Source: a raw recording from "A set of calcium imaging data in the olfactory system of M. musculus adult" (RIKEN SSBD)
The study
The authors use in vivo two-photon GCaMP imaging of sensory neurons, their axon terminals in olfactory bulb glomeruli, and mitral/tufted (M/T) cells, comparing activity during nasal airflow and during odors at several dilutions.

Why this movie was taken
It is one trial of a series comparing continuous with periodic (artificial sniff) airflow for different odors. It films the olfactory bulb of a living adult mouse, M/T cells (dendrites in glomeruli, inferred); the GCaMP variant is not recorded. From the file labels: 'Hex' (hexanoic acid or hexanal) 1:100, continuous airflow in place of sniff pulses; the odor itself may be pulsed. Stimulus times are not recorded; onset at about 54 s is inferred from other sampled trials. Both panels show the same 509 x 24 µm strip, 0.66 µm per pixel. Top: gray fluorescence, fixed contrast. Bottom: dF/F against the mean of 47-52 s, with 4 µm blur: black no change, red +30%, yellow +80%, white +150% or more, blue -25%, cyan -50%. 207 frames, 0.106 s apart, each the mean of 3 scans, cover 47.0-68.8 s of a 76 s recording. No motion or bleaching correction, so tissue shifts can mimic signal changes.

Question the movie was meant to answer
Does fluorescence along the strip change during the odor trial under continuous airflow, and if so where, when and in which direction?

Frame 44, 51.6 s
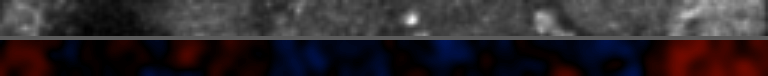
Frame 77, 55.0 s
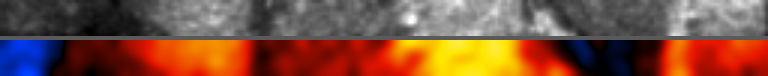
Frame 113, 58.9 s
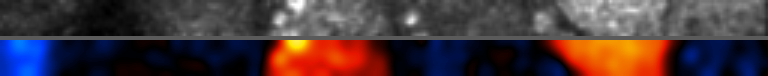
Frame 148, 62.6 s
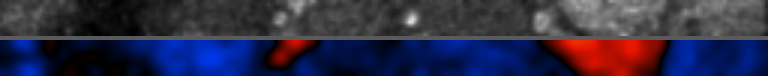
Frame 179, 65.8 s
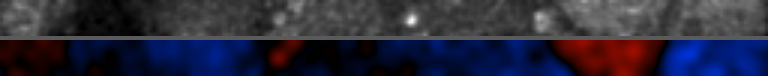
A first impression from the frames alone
Sustained, nearly unmodulated suppression that looks like a floor. Seen: the kymograph shows a fall within about 0.4 s of onset, then a plateau near -25 to -30% with almost no 0.6 s beat, and recovery by about 64.8 s. Cycling glomeruli elsewhere fall by tens of percent within about 0.4 s, so slow indicator decay is unlikely to explain the missing beat. Inference: the cells may be fully silenced, so the plateau marks their activity-free calcium level and implies considerable tonic activity under continuous airflow. Tonic inhibition from slow interneurons, or loss of sensory drive, could hold them there.

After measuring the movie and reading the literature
Odor quiets an airflow-driven bulb patch almost fully
In six of six recordings of one field, one patch of mouse olfactory bulb (probably the tip of a glomerulus) drops to a low, steady brightness during either of two odors, and in the two recordings with pulsed airflow about 85-90% of its airflow rhythm disappears, but not all of it.

At the left end of this strip lies a small region, about 48 micrometres long with a ring-shaped profile, that darkens when odor arrives while its neighbours light up. The first reader saw this correctly. In the main movie the fall has a time constant of 0.4 s, lasts through the odor and reverses over about 5 s. No 0.6 s beat above about 5% of the drop is seen in its plateau, although other glomeruli in the same frames beat strongly. Motion and frame averaging are unlikely causes. The fall repeats in six of six movies, with two odors.

The proposed complete silencing did not pass every test. In two of two periodic-airflow trials the region follows each artificial sniff before odor, so its indicator is fast enough. Odor pushes it below the troughs of that rhythm and removes most of it, but 9-15% survives, with the region's own spatial profile and a phase unlike its neighbours', so it is probably genuine.

A second test asks whether different starting levels end in the same place. Before odor the level varies by 24% between six trials, during odor by 8%. The slope of one on the other is 0.14 raw and 0.13 after subtracting the dark gap beside the region, against 0.95 for the same test after recovery. My earlier slope near zero held only after dividing by particular neighbours; one neighbour gave an uninformative value and the region's outer columns gave 0.26. Shared fluctuations shrink in five of six trials; the sixth had almost none to lose. The two estimates agree that odor removes about 85-90% of the activity-dependent signal. I put this at about 70%, complete silencing at 15%.

The missing beat by itself says little: after the last odor pulse the region recovers hardly at all within one cycle, so a lingering suppressor would hide much of a beat. Nor is '-25 to -30%' a calcium level, since background and detector offset remain, and tonic activity cannot be read from it. These are six trials of one field, probably one animal; odor, airflow mode and probably trial order vary together, and no airflow-off or dilution movie was available.

The mechanism is untested. Published M/T suppression often accompanies reduced glutamate input (PMC8059884), which suggests lost sensory drive; tonic inhibition is not excluded. Odor silencing of continuously active bulb neurons (PMC3578271) and airflow-sustained resting activity (PMC13116878) are in print. The probable source, Iwata et al. 2017, could not be opened. What remains possibly new is narrow: how much of one region's airflow signal survives odor.

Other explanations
1. Complete silencing, a true activity-free floor, as first proposed (15%). FOR: continuous trials show little beat and plateaus are similar. AGAINST: residual own-profile beat in 2 of 2 periodic trials, slope above zero raw and gap-subtracted, sag.
2. Only moderate suppression held by a suppressor that outlasts the 0.6 s cycle (10%). FOR: after the last odor beat recovery is only -9 to +18% of the drop at 0.6 s in the Hex trials, so a missing beat alone proves little. AGAINST: a ninefold loss of the airflow beat; a pulsed-suppressor simulation with recovery tau 2-4 s gives a beat of 10-20% of the drop versus at most about 5% seen in continuous trials.
3. Odor-time change from steady flow to pulses removes airflow drive (under 5%). AGAINST: under pulsed flow the region is strongly driven before odor, yet falls the same way.
4. Motion, focus, display or averaging (under 5%): see a check. Averaging 3 scans (0.106 s per frame) does not hide a 0.6 s beat, because the same pixels show it before odor. The 4 um blur affects only the dF/F panel. The unsubtracted offset does distort the depth.
5. Slow indicator: excluded for the beat.

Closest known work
Nearest: PMC8059884 (passages read). Suppressive M/T calcium responses are sparse and often co-occur with glutamate falling below baseline; it proposes reduced excitatory drive, including receptor-level inhibition. Same: odor-evoked fall of M/T fluorescence. Left as new: the estimate, in one region, of how much airflow-driven signal survives odor, across steady and pulsed airflow; not found in the passages read.
PMC3578271 (passages read): INHIBITED juxtaglomerular neurons are continuously active; odor cuts firing by a median 88%, sometimes to zero, and calcium falls. Differs: interneurons, OGB-1, no airflow control.
PMC13116878 (passages read): resting glomerular activity is partly airflow-driven, allowing graded decreases.
PMC6597857 (passages read): inhalation-linked suppression is rare and detection depends on baseline activity.
PMC11908152 (passages read): exclusively suppressed M/T glomeruli exist.
PMC7335155 (passages read): antagonism in sensory neurons, a candidate mechanism.
PMC12506969 (passages read): summarises Iwata 2017.
Iwata 2017: not accessible.

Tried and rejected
Taking the missing beat as proof of a floor: rejected, because recovery within one cycle is slight. Taking -25 to -30% as the silent calcium level: rejected, offset left in. Full silencing: not supported after the leak test and the background-subtracted slope. My first slope of 0.004 depended on normalising by neighbours; raw and gap-subtracted slopes are 0.13-0.14. Neighbour light as the source of the residual beat: unlikely. Motion and focus, slow indicator: rejected. Same slope test elsewhere: F 0.46, B 1.10, gap 0.62, so low slope is not general. ROI fits that failed in a check were redone; the blue-scale decode that stopped in a check was re-derived in a check.

